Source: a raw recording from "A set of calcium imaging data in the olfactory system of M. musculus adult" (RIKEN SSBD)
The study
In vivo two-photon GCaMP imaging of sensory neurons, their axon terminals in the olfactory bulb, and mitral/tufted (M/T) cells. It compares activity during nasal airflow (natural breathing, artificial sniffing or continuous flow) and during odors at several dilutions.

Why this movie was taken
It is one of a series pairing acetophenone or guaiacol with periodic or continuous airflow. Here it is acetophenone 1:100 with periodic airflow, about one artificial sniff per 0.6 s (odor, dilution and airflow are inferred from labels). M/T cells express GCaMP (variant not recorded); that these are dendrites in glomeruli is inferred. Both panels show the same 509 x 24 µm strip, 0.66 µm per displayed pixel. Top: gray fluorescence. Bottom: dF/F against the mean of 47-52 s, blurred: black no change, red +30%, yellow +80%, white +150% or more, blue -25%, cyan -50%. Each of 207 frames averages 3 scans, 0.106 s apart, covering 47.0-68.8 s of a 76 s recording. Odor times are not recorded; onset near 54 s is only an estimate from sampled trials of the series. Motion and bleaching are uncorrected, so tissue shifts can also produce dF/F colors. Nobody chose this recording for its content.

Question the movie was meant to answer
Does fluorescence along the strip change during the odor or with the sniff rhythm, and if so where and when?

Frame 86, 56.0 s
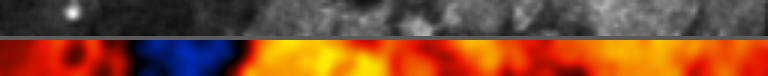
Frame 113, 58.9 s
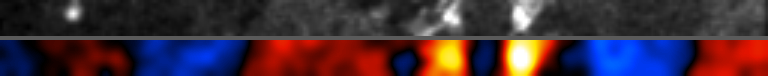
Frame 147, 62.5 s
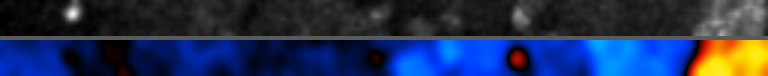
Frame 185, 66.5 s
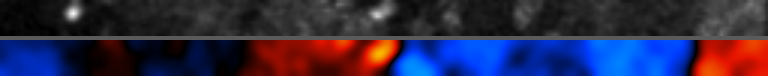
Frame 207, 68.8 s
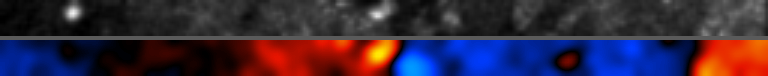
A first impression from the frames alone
After odor, mid-strip locks to a different phase of the airflow cycle. Before odor the mid-strip and patch alternate. From about 62.6 s they are high together and low together (both low at 62.5 s, both raised at 63.2, 65.6, 66.3 and 66.9 s). The notes measured a mid-strip shift of about 0.3 s and a far-edge shift of about 0.16 s, with the patch keeping its beat, so the air train itself probably did not slip. A glomerulus changing preferred airflow phase for at least 7 s after a stimulus is not explained by the background. One guess is that odor desorbing from the nose is delivered at a different flow phase than mechanical drive. Another is that a trough formerly set by inhibition has been released.

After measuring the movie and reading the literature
After acetophenone, glomeruli pulse half a sniff later
In both acetophenone recordings, and in neither of two with dilute guaiacol, parts of one mouse olfactory bulb strip change their timing relative to each other in the artificial sniff cycle for at least 7 seconds after the odor; most likely several of them now pulse a third to a half of a cycle away from before.

First, what cannot be settled: no nasal pressure, odor sensor or blank-valve trial accompanies these movies, so neither the cause nor the direction of flow in each half-cycle can be tested. The dilute guaiacol controls confound odor with strength, and all movies appear to show one field.

What is seen: before odor, the mid-strip leads a patch beside the bright spot by 0.22 s and the far edge trails the patch by about 0.19 s within each 0.6 s artificial sniff. After acetophenone all three pulse nearly together (lags +0.05 and 0.00 s). The second acetophenone trial gives almost the same values; guaiacol keeps the original order. The mid-strip's timing separates completely: 12 of 12 cycles before and 12 of 12 after do not overlap, and likewise 12 and 13 in the second trial. The new order lasts to the end of the excerpt at 68.8 s. It is not a prolonged odor response, because during odor the mid-strip moves the other way.

Who moved? On a fixed 0.599 s clock, mid moves +0.28 s, edge -0.18 s (or +0.42 s) and the patch hardly at all. The clock period matters, but guaiacol supports it: 9 of 9 measurable regions return to phase in each movie. In acetophenone only 3 of 9 and 3 of 10 regions do so by 66-69 s; a 0.35 s slip of the air train would account for 5 of 9 and 6 of 10. That counts against my reading, though dim regions contaminated by bright neighbors inflate the slip count. Against a slip, the patch beats through odor offset at 0.58-0.67 s in both trials while the edge skips to 0.97 s; two bright spots return toward their original timing; guaiacol trials show no slip. A bright-spot wobble agrees in one trial and disagrees in the other. I put an unbroken train at about 75%.

Under continuous airflow after acetophenone (one movie), mid and edge fall to about half their earlier level and do not pulse. Post-odor excitation therefore appears to need interrupted flow. Leftover odor building up in still air would explain this, and so would rebound or disinhibition after each puff. Neither is tested. Mid's growth over several seconds is mildly against leftover odor; the edge's decline after 63 s mildly for it.

Three-scan averaging, gamma and blur cannot produce the change; shifts are identical with or without gamma correction.

Persistent OFF activity is known in mouse bulb (PMC13066794), and odor advances mitral timing during stimulation (PMC7378796). What may be new is the lasting post-odor change of phase under controlled airflow. The likely source paper could not be read.

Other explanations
Air-train slip of about 0.3-0.35 s at acetophenone offset, about 18%. For: 5 of 9 and 6 of 10 regions within 0.1 s of a 0.35 s slip; mid (main) and edge (both) skip to about 1 s at offset; spot wobble in 99 moved. Against: patch intervals 0.58-0.67 s across offset in both movies, spots B and C return, 0 of 2 guaiacol trials slip. Even a slip would leave changed relative phases (patch and edge against mid) to explain.

Optical leakage from bright mid and edge, about 3% as whole cause. For: dark gaps carry up to 0.038 rhythm after odor; the patch's right margin drifts slightly more. Against: the brightest regions shift most, and the patch had this phase before odor across its width.

Processing: three-scan averaging (0.106 s), blur, gamma and excerpting. Averaging limits timing to a fraction of a frame and cannot create a 0.27 s change present after and not before. Shifts agree within 0.003 s with and without gamma inversion. Baseline 47-52 s does not affect the gray channel used. The excerpt ends at 68.8 s, so total duration and full recovery are unknown. Artefact of this kind, under 2%.

Indicator kinetics or waveform only, about 2%. Against: rise times move, and mid moves oppositely during odor.

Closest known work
Nearest opened: PMC13066794 (passages). Mouse bulb OFF responses persist after odor and are anticorrelated with ON responses; release of inhibition is suggested. Same: seconds-long post-odor activity. New here: its timing within a controlled airflow cycle, changed relative to before and during odor.
PMC7378796 (opened): during odor putative mitral cells advance about 60 ms, tufted cells do not. Same: odor changes sniff phase. Differs: shift is during odor and smaller; no post-odor phase in what I read.
PMC3610170 (passages): offset responses can come from sniff bursts; natural breathing, no post-odor phase in passages read.
PMC3027679 (passages): imposed nasal flow rate reshapes M/T responses; odorant sorption depends on flow; no post-odor phase in passages read.
PMC6397952 (passages): M/T cells signal concentration decrements by sniff counts.
PMC4672005 (passages): methods and references only in what I read; abstract reports adaptation changing temporal profiles.
Not read: Patterson, Lagier and Carleton 2013 (odor afterimage), cited in PMC13066794; the id I tried was unavailable.

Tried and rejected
Absolute phase as sole evidence: rejected because 0.003 s in assumed period moves it by 0.08 s; replaced by lag to the patch. Bright-spot wobble as airflow clock: holds in main, moves in 99 and 104, so unreliable. Dim-region phases: leakage not separable. Post-odor period 0.5925-0.5935 s in acetophenone vs 0.600-0.601 s in guaiacol: could be slow phase drift of several regions, a faster train not fully excluded. Continuous-flow movies as phase controls: no consistent rhythm. The first reader's 'trough released from inhibition' alone: post-odor peaks are well above pre-odor level, so extra drive or strong disinhibition is needed.

